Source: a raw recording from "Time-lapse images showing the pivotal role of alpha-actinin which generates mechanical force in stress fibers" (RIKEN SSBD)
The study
The authors compare mouse C2C12 myoblasts expressing an shRNA against all four isoforms of the actin crosslinker alpha-actinin (a knockdown, not a knockout) with cells expressing a non-targeting shRNA. The collection holds confocal time-lapse of stress fibers, FRAP of GFP-actin, and phase-contrast movies of sparse cells on fibronectin-coated glass or soft gel.

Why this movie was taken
It is one of several control recordings in a single-cell migration assay, made for comparison with knockdown cells and with glass. Live non-targeting shRNA cells were seeded sparsely on a 2.3 kPa fibronectin-coated polyacrylamide gel and grown overnight. Single panel; grey is phase contrast, with no fluorescent marker (Nikon BioStation IM, 37 °C, 5% CO2). 25 frames, 10 min apart, 0 to 240 min; 0.441 µm per pixel, field 353 x 265 µm. No stimulus or drug is recorded. Seven focal planes 2 µm apart were taken per time point; one plane, the sharpest overall, is shown throughout, so features may leave focus. Contrast is fixed, and bright halos can clip; drift and background are uncorrected. Whole-field brightness changes are probably instrumental, and stationary blurred rings or shading probably out-of-focus material or optics (both inferred).

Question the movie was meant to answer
How, if at all, do control cells on a soft gel change position and shape over 4 hours?

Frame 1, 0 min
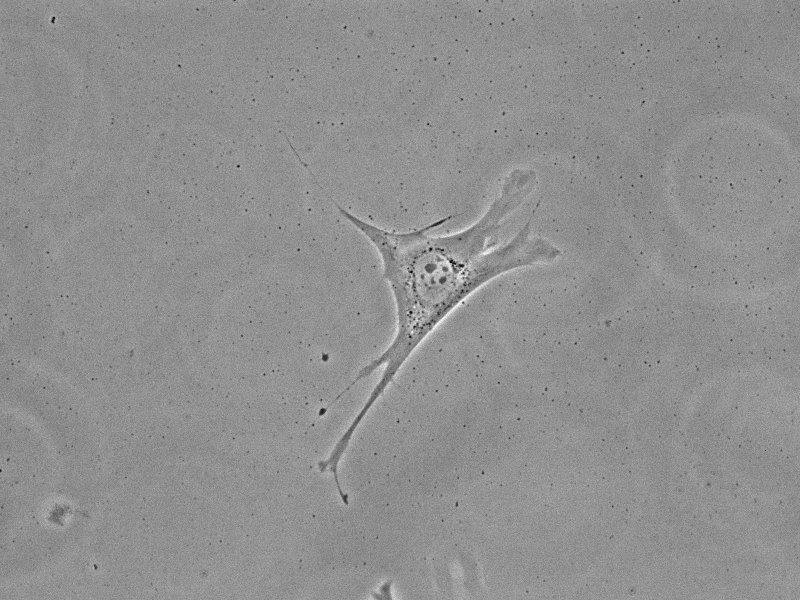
A single C2C12 myoblast, with normal alpha-actinin expected because its shRNA is non-targeting, is spread on a soft fibronectin-coated gel and pulling in several directions at once. Myoblasts crawl by polymerizing actin to push out a front, gripping fibronectin through integrin adhesions, and using myosin II to contract actin bundles that alpha-actinin crosslinks, until the rear lets go. A 2.3 kPa gel yields to that pull; in other adherent cells, such compliance generally limits adhesion growth and stress-fiber tension. The recording asks how far this baseline machinery moves and reshapes the cell in 4 hours, for comparison with knockdown cells and glass.

The cell is multipolar, spanning roughly 165 µm. Two broad arms with blunt, flattened ends are candidate leading edges, while the long process on the opposite side narrows to a forked tip, and a hair-thin strand extends from a third corner, probably a retraction fiber. The smooth inward-curving edges between these arms suggest cortical tension held at anchored tips. An intact nucleus with dark nucleoli, ringed by granules and vesicles, indicates a living interphase cell. Another cell may just enter the field at its lower border. One frame cannot show which arm leads.

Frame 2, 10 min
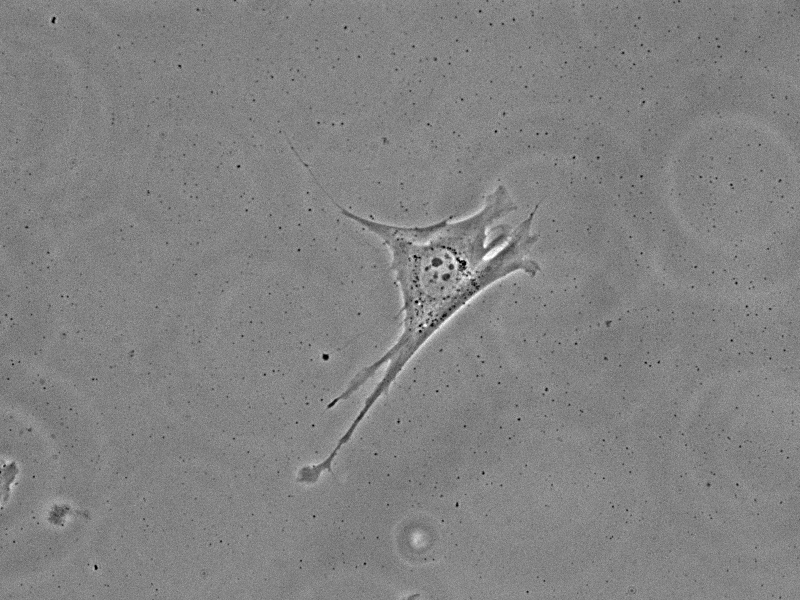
The myoblast is redistributing its protrusions while its body stays in place. Both broad arms pull back about 10–15 µm and their ends become ragged and pointed, as the clear gap between them widens. Across the cell, one branch of the long process's forked tip swells into a flat paddle reaching roughly 8–10 µm farther, while the other branch withdraws almost entirely. The arms I called candidate leading edges are therefore retreating for now.

Probably adhesions at the arm tips weakened under myosin II pull while new actin polymerization spread the paddle; the frames cannot separate lost adhesion from increased contraction. The neighbouring side process broadens, and the slender spur beside the upper arm becomes incorporated into a continuous margin, suggesting membrane filling between anchored points. The nucleus shifts only about 2 µm and the hair-thin strand keeps its attachment, so the cell has changed shape without yet migrating appreciably.

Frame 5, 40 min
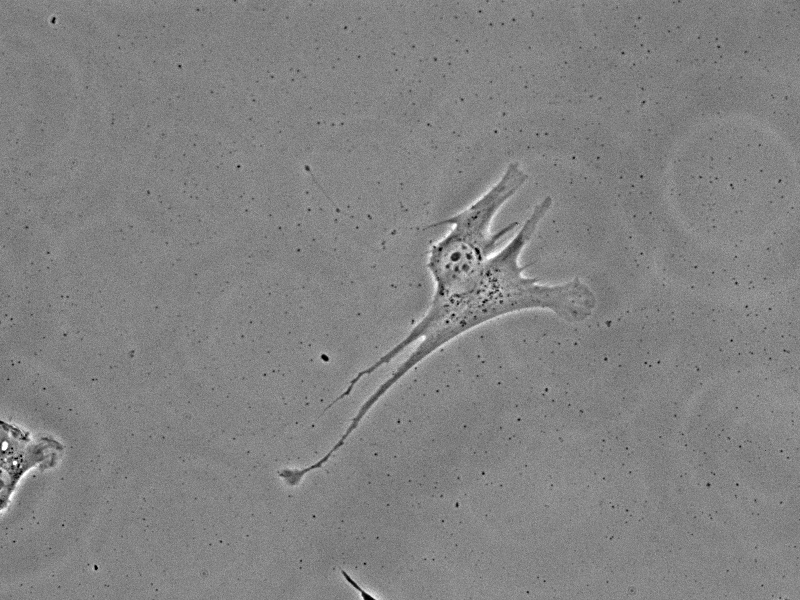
The myoblast is polarizing: it has given up one corner and is now advancing on the arm side, so the retreat I noted at 10 min was brief. The corner with the hair-thin strand holds until about 20 min, then collapses by 30 min, drawing in roughly 35 µm in total. A thread and a trail of specks stay on the gel, supporting the retraction-fiber reading and suggesting that the membrane tore or its links to the matrix broke while some contacts held.

The lower of the two broad arms meanwhile extends about 30 µm into a rounded, flattened fan, probably through branched actin polymerization, while the upper arm gains about 10 µm. The nucleus moves about 10 µm toward the arms, and granules gather at the base of the fan-tipped arm. The long process still grips at its tip, which fluctuates rather than advances, and its side process thins to a kinked strand. Rear release therefore remains incomplete. Neighbouring cells also reach into the field.

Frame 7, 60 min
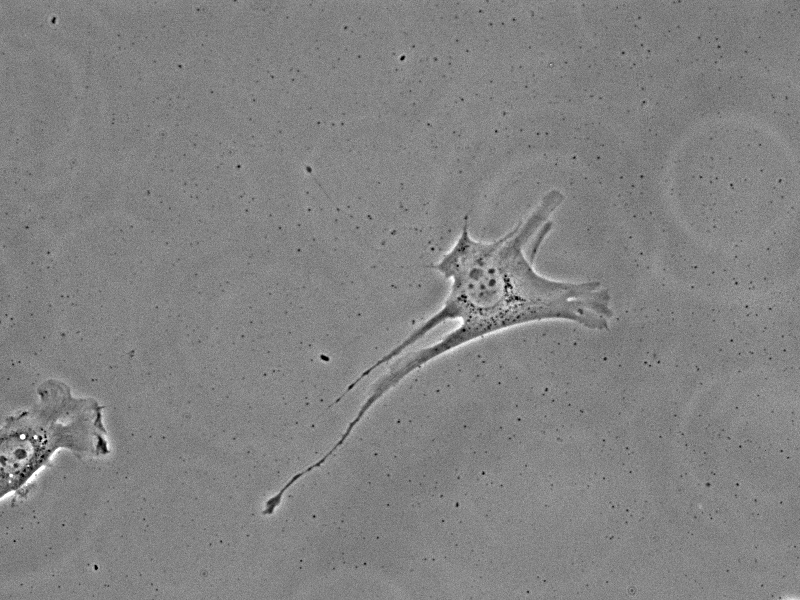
The myoblast is settling on the lower fan as its strongest front, but it is stretching rather than releasing its rear. The uppermost arm, beside the nucleus, collapses, withdrawing roughly 20 µm by 50 min and another 10 µm by 60 min to a small spike. The arm next to it broadens into a thin blade by 50 min, then narrows and splits, so that protrusion is unstable. The lower fan gains only about 8 µm and its edge breaks into fingers, probably because parts of it are poorly anchored.

The nucleus moves about 13 µm toward these arms, granules still beside it, and the side process straightens, consistent with actomyosin pulling the body forward against gripping rear tips. Meanwhile the long process's tip advances about 15 µm the opposite way, which revises my view at 40 min that it merely fluctuated: this "rear" can still protrude. End to end, the cell lengthens by roughly 15–20 µm. The neighbour entering the field spreads its own broad fan by 50 min, whose edge has darkened and folded by 60 min.

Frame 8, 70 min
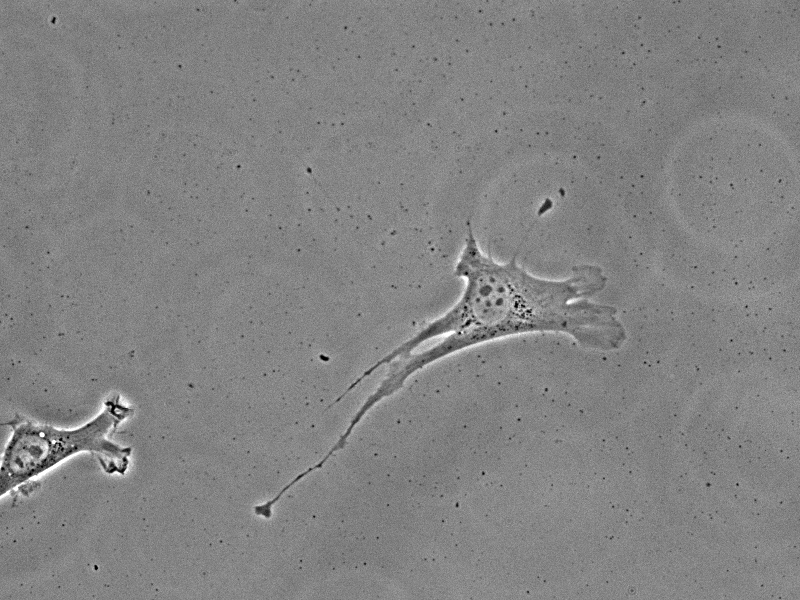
The myoblast is resolving its competition between protrusions: it gives up the unstable blade and commits to the fan side. The blade's margin collapses by about 35 µm, leaving two dark remnants on the gel, the larger one joined to the body by a thin thread. Its tip probably held to fibronectin while contraction pulled the arm away, as at the corner lost by 30 min. The lower fan spreads again and gains about 5–10 µm, and a second lobe opens beside it, so the front is now broad but cleft.

The nucleus moves roughly 8 µm away from the lost blade, and the back corner near it draws in by about 9 µm, consistent with redirected actomyosin pull. The rear still grips: the side process tip is fixed, and the long process's tip flares and creeps about 4 µm further out.

The neighbour's fan splits into two narrow arms whose tips reach about 10 µm beyond its earlier edge. Their dark, haloed, crumpled ends are thicker, probably ruffles lifting where adhesion is poor.

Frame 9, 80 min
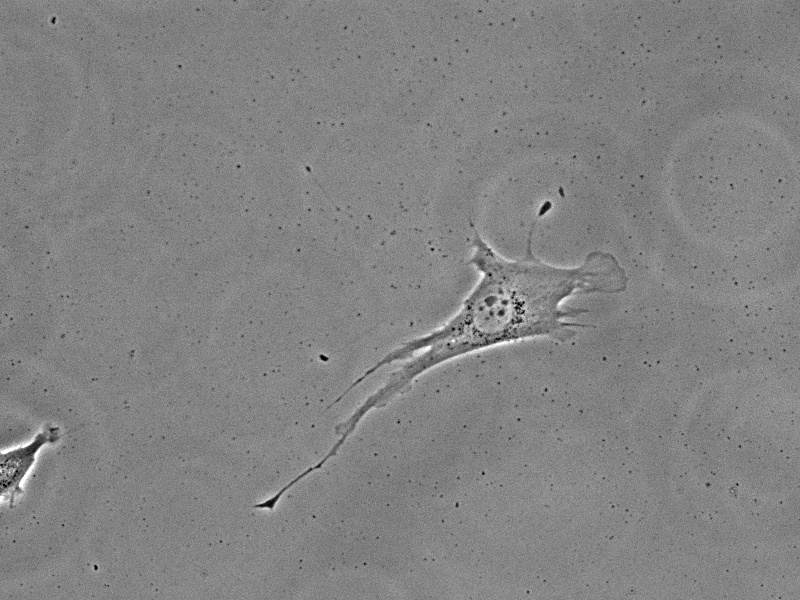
The myoblast switches its lead from one front lobe to the other, so the lower fan I called its strongest front was not a lasting commitment. That fan collapses by about 20 µm, leaving thin spikes where its edge had been, probably retraction fibers at surviving adhesions. The second lobe meanwhile spreads into a smooth, rounded fan about 9 µm farther out, consistent with actin polymerization persisting there while adhesion fails next door.

The nucleus moves about 6 µm, still away from the lost blade, and the back corner draws in by a few micrometers. The thread to the larger remnant stays anchored while its root slides roughly 7 µm frontward along the cell margin. At the rear, the long process's tip holds its place but tapers from a flare to a point, suggesting tension on a maintained grip, and a small lobe opens along its shaft.

The neighbour loses its lower arm and pulls the other back by about 33 µm, trailing fine strands. Its body thickens and shifts out of the field, supporting poor adhesion at those ruffled ends.

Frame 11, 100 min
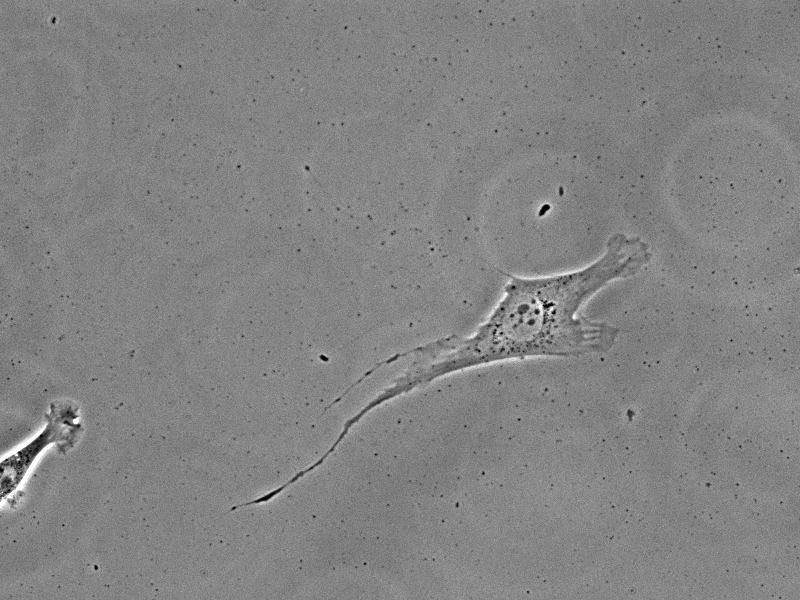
The myoblast keeps two fronts running while its body follows, so my 80 min reading of a switch in lead was too strong: the collapsed lower fan recovers. By 90 min thin membrane refills between its surviving spikes, and by 100 min a ribbed lobe reaches about 10 µm past them, probably because remaining adhesions gave new actin growth a foothold. The upper lobe becomes spiky, then re-forms a ruffled fan roughly 15 µm farther out, leaving a deep cleft between the two.

The nucleus moves about 14 µm frontward in two nearly equal steps. During the first, the thread to the large remnant disappears and the back corner draws in sharply, consistent with lost tethers easing forward movement, although the body keeps its pace afterward. The rear still grips: the side process stays fixed and thins to a beaded strand, while the long process's tip extends a slender filament about 10 µm outward, so stretching outpaces release.

The neighbour re-spreads a ruffled fan by 100 min, so its retraction was reversible.

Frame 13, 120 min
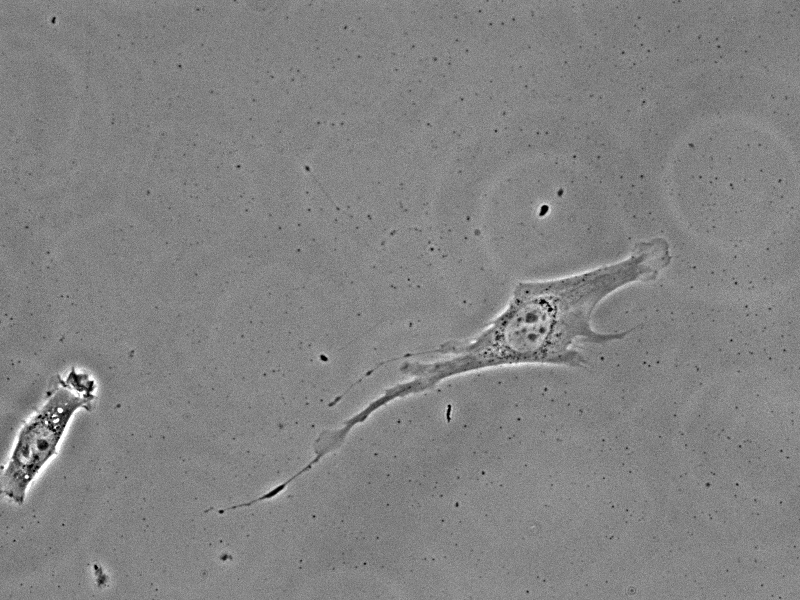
The myoblast now favours its upper front, though that lead is still built by trial and error. The upper lobe splits into two narrow prongs by 110 min without net gain, then membrane refills into a rounded fan about 8 µm farther out. The lower lobe fails again as a sheet, its broad margin withdrawing roughly 15 µm by 120 min, yet one corner shoots out as a thin curved spike about 14 µm past the lobe's 110 min tip. Because the spike covers new ground, it is probably a fresh actin-driven protrusion rather than a retraction fiber. The nucleus moves only about 5 µm, in a back-and-forth path.

The side process slips at last, its tip drawing back about 6 µm into a bead, a first sign of release there. The long process instead extends its filament another 11 µm outward. A flat lobe opens on its shaft by 110 min, and a similar lobe sits about 25 µm nearer the tip at 120 min, possibly one travelling wave of actin-driven protrusion.

The neighbour, more compact, carries its nucleus about 20 µm forward by 110 min, then nearly stalls as its broad fan crumples into thick ruffles. Phase-bright vesicles behind them are possibly macropinosomes.

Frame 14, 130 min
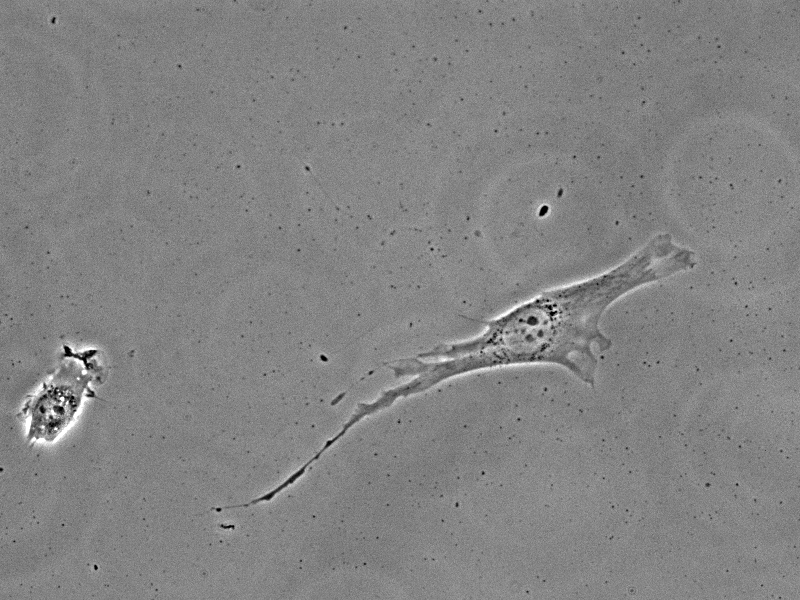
The myoblast advances both fronts while its nucleus stays almost still, so protrusion and body movement are uncoupled for now. The upper front reaches about 11 µm farther as two points joined by thin membrane. The lower lobe loses its curved spike but refills as a small scalloped fan, with one corner about 11 µm farther out, another reversible recovery.

The back corner beside the nucleus collapses to a smooth margin. The side process is reduced to beads on a barely visible thread, and its bulbous tip swells and slides about 2 µm toward the body. It is therefore probably still tethered and slowly losing its grip, with the strand's contents drained into the beads. The long process's filament stops extending but keeps its grip. Its shaft lobe flattens away without clearly reappearing outward, which weakens my travelling-wave idea.

The neighbour's stall was brief: its rear draws in roughly 25 µm and its nucleus advances about 17 µm, while its front gains perhaps 9 µm. It becomes shorter and thicker, consistent with rear contraction after adhesions release. Visible nucleoli argue against mitotic rounding.

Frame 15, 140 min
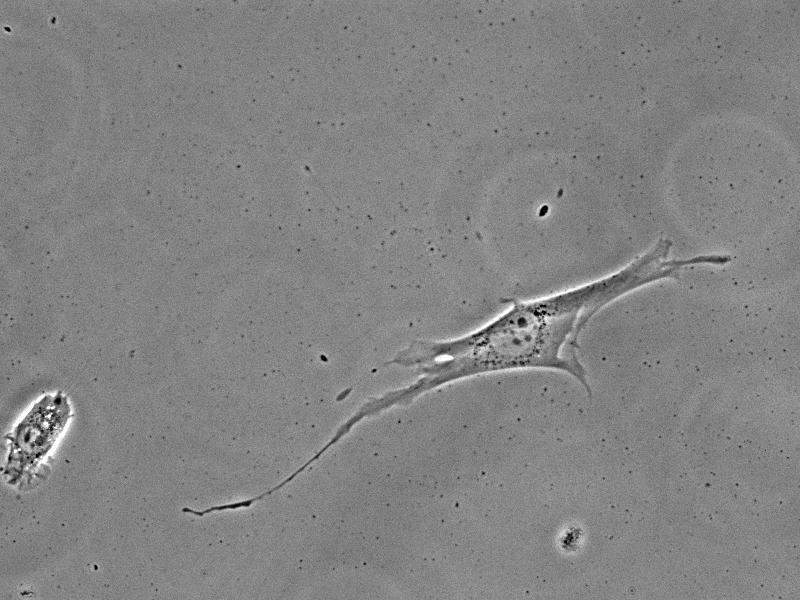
The myoblast loses ground at its front: both leading lobes collapse, and the nucleus makes its first clear backward step, about 5 µm toward the rear. The lower fan gives up its outer corner, leaving a folded margin and a curved spike. The upper front loses the membrane between its two points, yet one point extends as a rod roughly 15 µm farther. With broad frontal grip reduced, tension from the anchored rear probably draws the body back.

Rear protrusion persists. The long process's tip resumes growth, gaining about 13 µm, and a dark swelling now lies about 25 µm farther along it while the shaft behind thins. That partly revives my travelling-wave idea, though local refilling could look the same. Membrane also fills most of the slit beside the old side process, leaving a small hole, while that process's bulb slides another 3 µm bodyward.

The neighbour reverses polarity: its ruffled front withdraws about 20 µm, trailing fine strands, its nucleus moves back about 15 µm, and a ribbed fan spreads from the former rear. The shortening at 130 min therefore preceded a turnaround rather than sustained advance.

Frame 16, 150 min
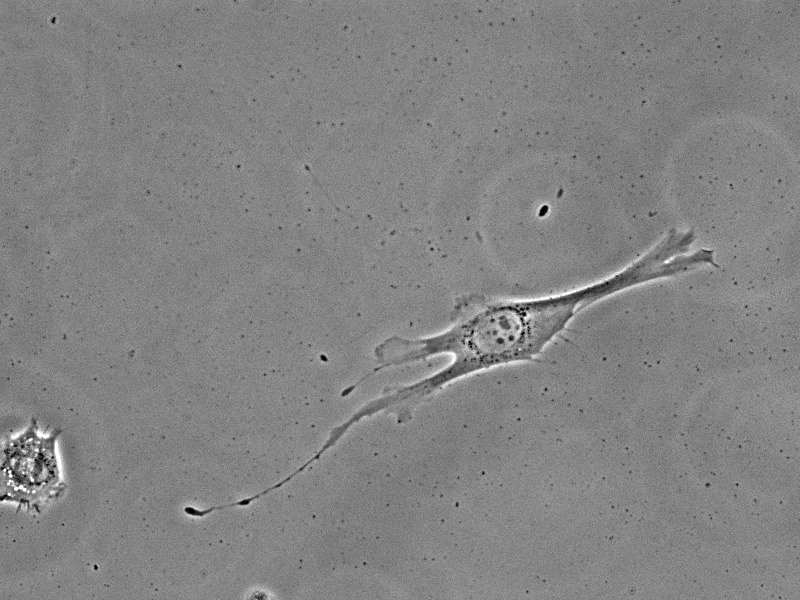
The myoblast now gives up its lower front almost completely and shifts protrusion toward its rear, so its forward polarity is weakening. The lower fan withdraws about 25 µm, leaving short spikes, probably retraction fibers. The upper front persists as a forked arm: its rod thickens and shortens by about 6 µm, while the other point gains roughly 9 µm. The nucleus slips back another 7 µm, consistent with rear tension outweighing the narrowed frontal grip.

A thin ruffled lobe opens at the back corner beside the nucleus and a rounded paddle spreads near the old side process, as the hole between them and the long process reopens into a deep cleft. The strand linking the cell to the side process's bulb is distinct again, and the bulb slides another 2–3 µm bodyward, supporting a surviving tether that is being reeled in. The long process's tip stops extending but swells as the shaft behind it thins into beads, favouring outward-moving material.

The neighbour's nucleus continues its reversal by about 13 µm, but its ribbed fan shrinks to spikes.

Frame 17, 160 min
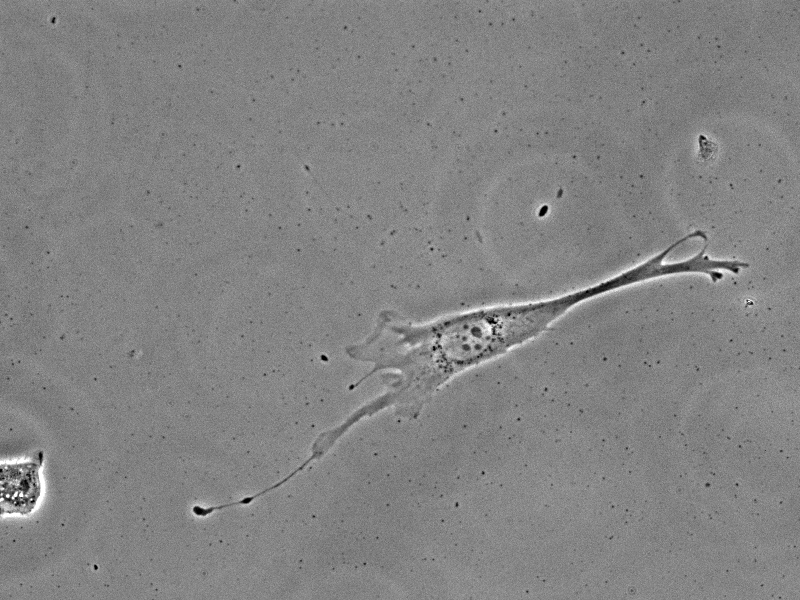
The myoblast reverses polarity: its body now travels toward the former rear, which has become its broadest protrusive edge. The nucleus jumps back about 14 µm, about twice the previous step, and its nucleoli show it turning by roughly 15–20° as it goes. The rear paddle and back-corner lobe merge into a thin, scalloped lamella reaching about 13 µm farther, and membrane fills most of the deep cleft beside the long process. Branched actin polymerization probably drives this sheet, giving the cell new adhesions to pull on.

The old front becomes a tail without letting go. Its arm thins, one point is reduced to a slender loop, and the other extends about 14 µm, so opposing ends still stretch the cell. Dark granules cluster on that side of the nucleus, the lower front's spikes vanish, and its margin smooths.

The long process's tip slips back about 4 µm while the swelling behind it barely moves, which argues against my outward-moving material. The neighbour retracts its spikes and continues out of the field.

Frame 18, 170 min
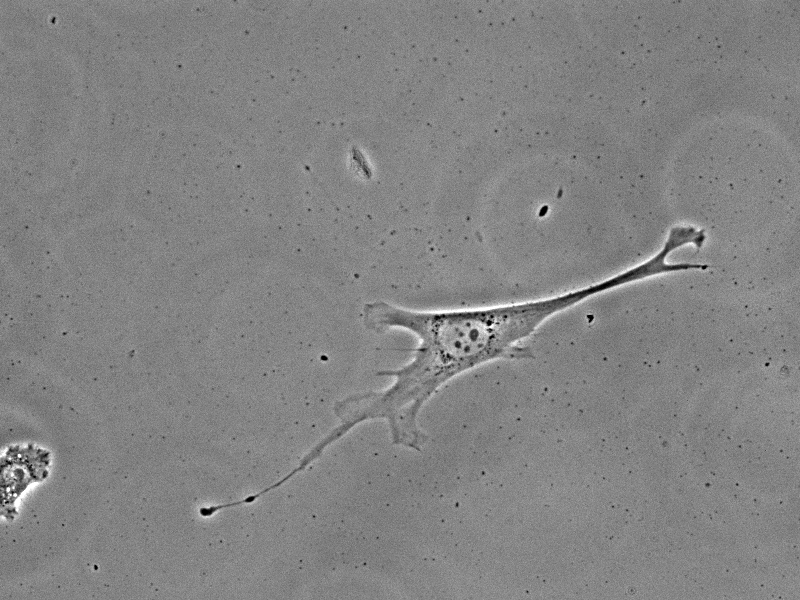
The myoblast's new leading sheet breaks up before it can carry the body farther, so the polarity reversal I described at 160 min stalls: after its 14 µm jump, the nucleus barely moves, although it keeps turning in the same sense by another 25–30°. The lamella's middle collapses by up to about 35 µm, leaving fine spikes, probably retraction fibers, along a deeply curved margin. Its flanks survive as a blunt back-corner arm and a rounded paddle beside the long process, while another lobe grows about 15 µm from the opposite side of the body. Actin-driven protrusion probably outlasts adhesion only where contacts hold. The side process's bulb is gone; having slid bodyward on its strand, it was probably reeled into the cell, completing that release.

The old front remains active: its longer point withdraws about 19 µm, yet membrane fills much of the slender loop into a small fan. The long process's tip slips inward another 4 µm, so the cell shortens from both ends.

The neighbour flattens and spreads a ruffled lobe back into the field, so its departure was not sustained.

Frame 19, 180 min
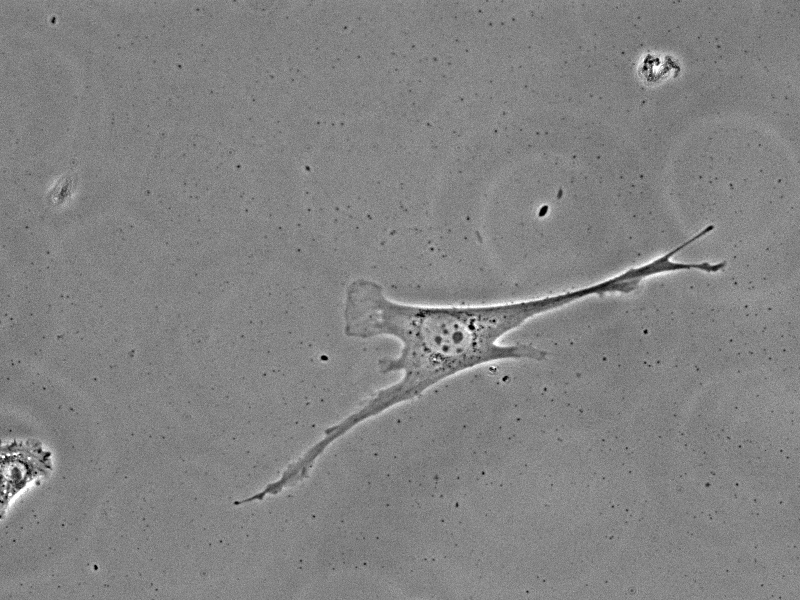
The myoblast resumes its reversal, so the stall at 170 min was brief: the nucleus moves about 8 µm toward the back corner, where the blunt arm opens into a thin fan that is roughly twice as broad and reaches 8–9 µm farther. The paddle beside the long process and the lobe on the opposite side of the body both collapse. One front may be winning as actin polymerization persists on its surviving adhesions, though earlier fans here failed within 10–20 minutes.

The long process loses ground, its tip drawing in about 14 µm while the beaded strand becomes a thicker, ragged shaft. This is consistent with the tip's grip failing under contraction and the strand shortening as tension eases.

The old front still resists as a tail. Its small fan shrinks to a spike, but the other point thickens and gains about 8 µm, a ruffled lobe opens along the shaft, and a spur nearer the nucleus lengthens. Protrusion therefore remains poorly confined to one end.

